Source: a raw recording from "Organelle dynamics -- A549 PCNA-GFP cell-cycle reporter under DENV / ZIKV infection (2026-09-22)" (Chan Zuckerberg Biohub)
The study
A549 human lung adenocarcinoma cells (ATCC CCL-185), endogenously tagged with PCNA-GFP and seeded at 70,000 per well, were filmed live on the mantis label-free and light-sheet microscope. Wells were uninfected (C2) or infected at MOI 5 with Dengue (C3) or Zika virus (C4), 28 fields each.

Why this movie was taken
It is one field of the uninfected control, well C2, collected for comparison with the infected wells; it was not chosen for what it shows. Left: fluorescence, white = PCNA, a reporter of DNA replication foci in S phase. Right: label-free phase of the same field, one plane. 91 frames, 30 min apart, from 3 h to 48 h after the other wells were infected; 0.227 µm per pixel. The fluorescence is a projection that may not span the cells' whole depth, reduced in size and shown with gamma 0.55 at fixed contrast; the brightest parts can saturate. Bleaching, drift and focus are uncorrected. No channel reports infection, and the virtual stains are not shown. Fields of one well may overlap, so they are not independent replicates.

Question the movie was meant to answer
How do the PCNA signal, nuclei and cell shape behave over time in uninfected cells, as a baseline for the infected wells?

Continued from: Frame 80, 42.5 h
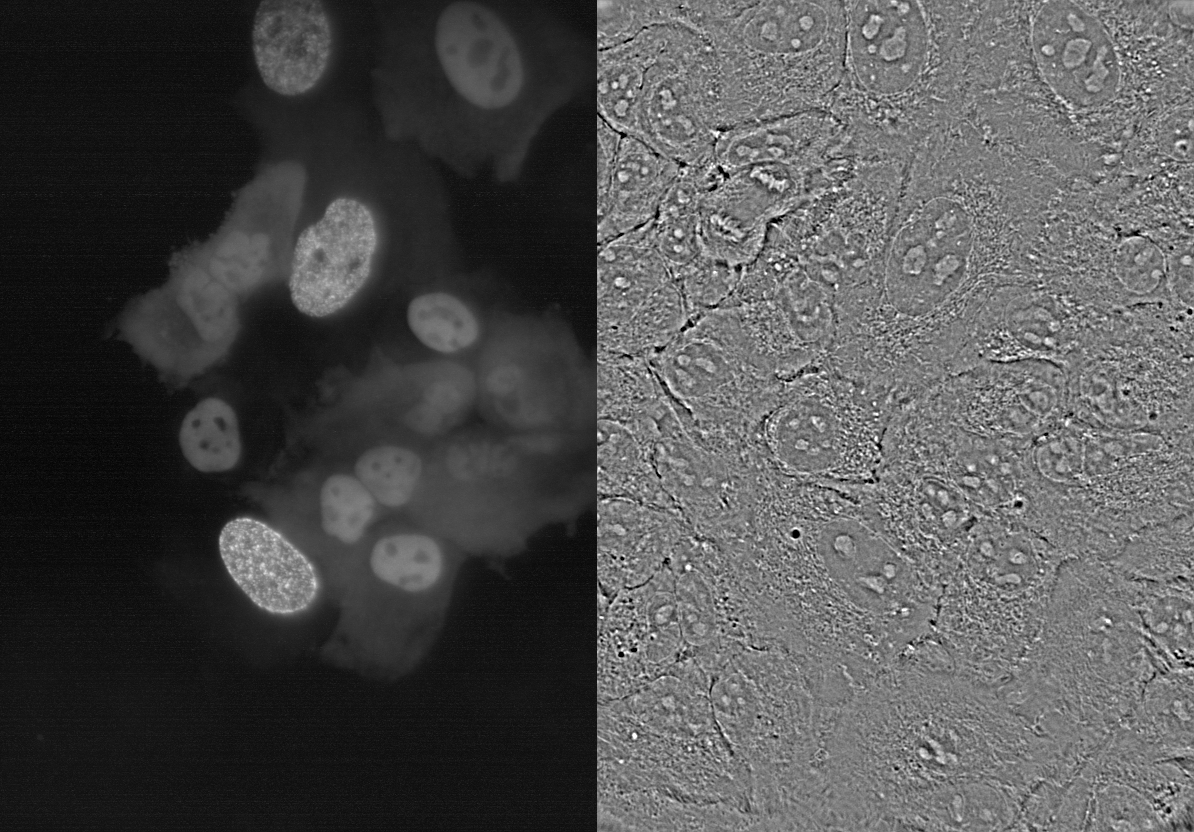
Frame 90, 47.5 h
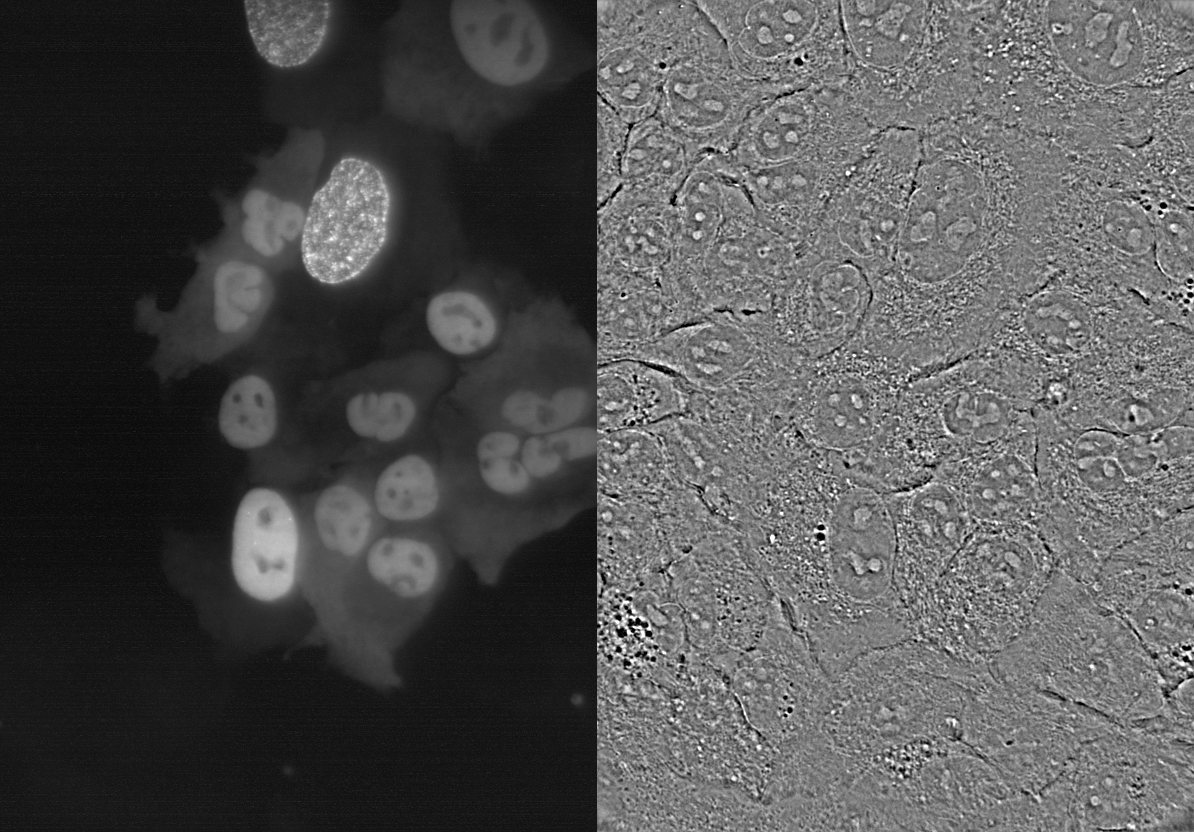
The lowest cell finishes S phase and enters G2. Its PCNA foci coarsen by 45.0 h, shrink to sparse, intense spots in refilling nucleoplasm at 46.0 h, and give way to even PCNA with a few puncta by 46.5 h, as clamps unload from the last heterochromatin. This S phase took about 14.5 h despite the 24 h wait before it, so the long delay did not slow replication. Its nucleus is now far brighter than the even nuclei of the newborns, consistent with PCNA accumulating through S phase. The central nucleus's foci coarsen and its rim brightens, suggesting mid to late S.

The three products of the tripolar division keep importing PCNA but rebuild deeply lobed nuclei, the lower one in several closely packed pieces. One product has small PCNA-positive bodies beside its nucleus from about 44.5 to 47.0 h, probably micronuclei from stray chromosomes, no longer distinct at 47.5 h. Boundaries between the three cells become visible in phase. None shows foci, nor do the four newborns after about 13 h, consistent with G1. The daughters born by 39.0 h regain clearer but folded nuclei.

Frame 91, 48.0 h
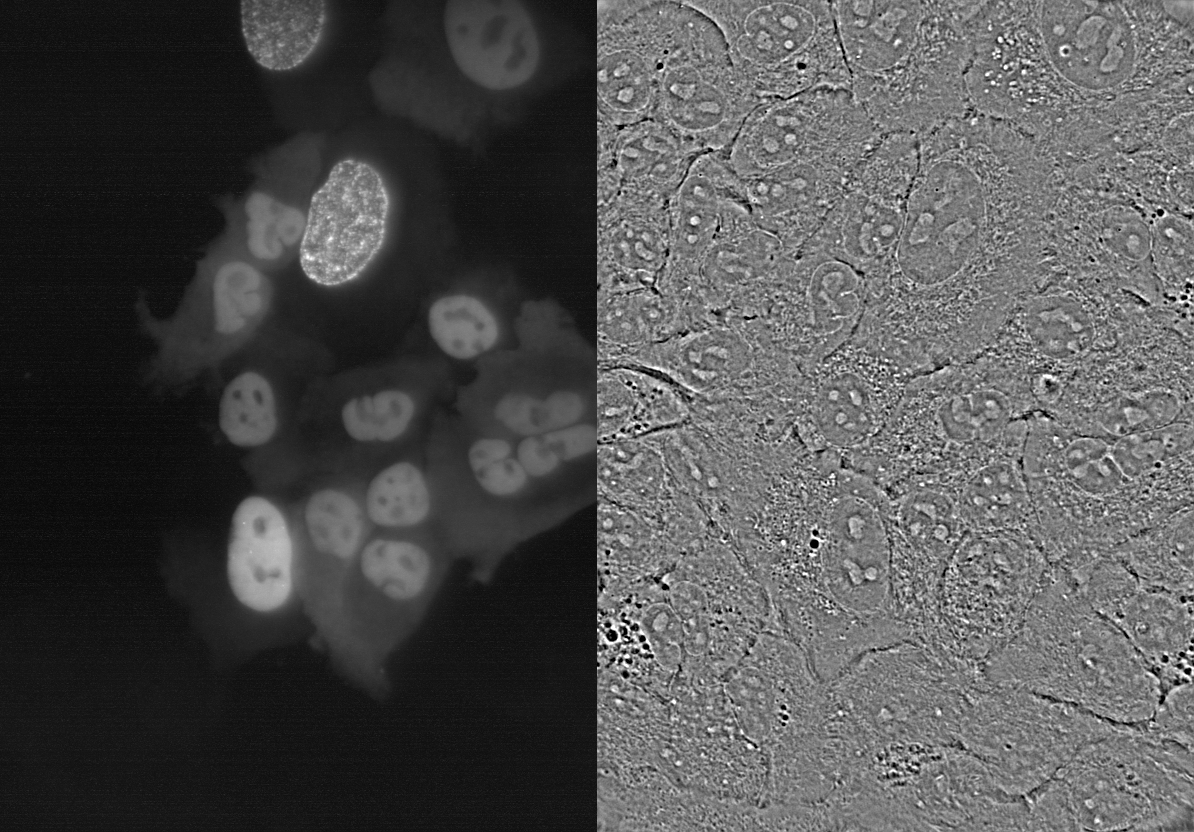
The central nucleus advances further into S phase. About 10.5 h after it began replicating, PCNA gathers into coarser clusters with darker nucleoplasm between them and a stronger rim, as more clamps probably work on late-replicating peripheral chromatin. At the 14 to 15 h pace of the other cells, it would finish after the movie ends.

The lowest cell remains in G2 with an intact nucleus, clear nucleoli and a few tiny puncta, perhaps the last forks or repair sites. About 1.5 h after its PCNA became nearly even, it has not yet reached the shortest G2 seen here, about 2 h.

The tripolar products keep lobed, foci-free nuclei. Seams of low PCNA and edges in phase now separate the three cells, so each has its own body, though abscission itself cannot be judged. The other newborns also lack foci, and so does the remaining sister of the compact pair, at least 45 h after its birth.

As a baseline, these uninfected cells show S phases near 14 to 15 h and G2 of roughly 2 to 4 h, but widely varying G1, with an abnormal mitosis occurring without virus.

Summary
PCNA clamps that ride replication forks report the cell cycle here: even in G1 and G2, focal in S phase, cell-wide once the envelope breaks down. A cell replicating at 3 h finished by 7.5-8 h and divided at 10.5 h. Its two daughters started S phase at 16 and 17 h and divided at 34.5-35 h, giving a G1 of about 6 h and a cycle near 24 h. Two large cells entered S phase at 12.5-13.5 h, finished at 27-28 h and divided at 30-32 h. The central one's daughters both began replicating at 37-37.5 h, after a G1 of about 7 h.

In the compact pair already present at 3 h, one sister entered S phase at 21 h and divided by 39 h; the other showed no foci through 48 h. The lowest cell waited until 32 h and finished S phase at 46.5 h. A very large cell split three ways at 41 h.

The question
The movie answers this partly. PCNA gives a clear baseline: foci at 14.5 h, coarse late-S foci at 30 h, diffuse mitotic PCNA at 30 and 39 h, and a bright, even G2 nucleus at 48 h. S phase took about 14-15 h and G2, from nearly even PCNA to envelope breakdown, about 2-4 h, while G1 ranged from about 6 h to over 24 h. Nuclei of the pair born at 10.5 h grew from roughly 190 µm² at 12 h to over 300 µm² before division. Cells round up, bleb and re-spread, PCNA-poor neighbours also divide, and the layer becomes crowded by 39-48 h. Limits are one field, few tagged lineages, births before 3 h unseen and no infected comparison. Lobed nuclei also occur in another uninfected field of this well. Lobed nuclei and abnormal mitoses alone therefore cannot be read as viral effects.

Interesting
1. S phase stays near 14-15 h, and about 15.5 h in a cell timed in another field of the well, despite very different G1 lengths. Other human cells also show phase lengths uncoupled from one another (PMC6423720), but HeLa S phase takes only about 7 h (PMC11311332). Tagging, light or the line itself could slow it. I am fairly confident of the durations, not the cause. EdU pulses in untagged, unilluminated cells would test it.

2. Two sister pairs enter S phase within about an hour of each other, but the compact sisters diverge: one cycles, the other shows no foci in 45 h. Replication stress can send TP53 wild-type lung cancer cells into p21-dependent quiescence (PMC11876327), so unequal inherited damage is a possible cause. The divergence is clear; the cause is a guess, and their common birth was not filmed. CDK2 and p21 reporters would test it.

3. A very large cell divides into three at 41 h, leaving lobed nuclei and possible micronuclei, with boundaries between the three cells visible at 48 h. Genome doubling with extra centrosomes could explain this. The three-way division is clear, the cause is a guess, and abscission is unproven. Centrosome and histone labels, a membrane marker and chromosome counts would test it.

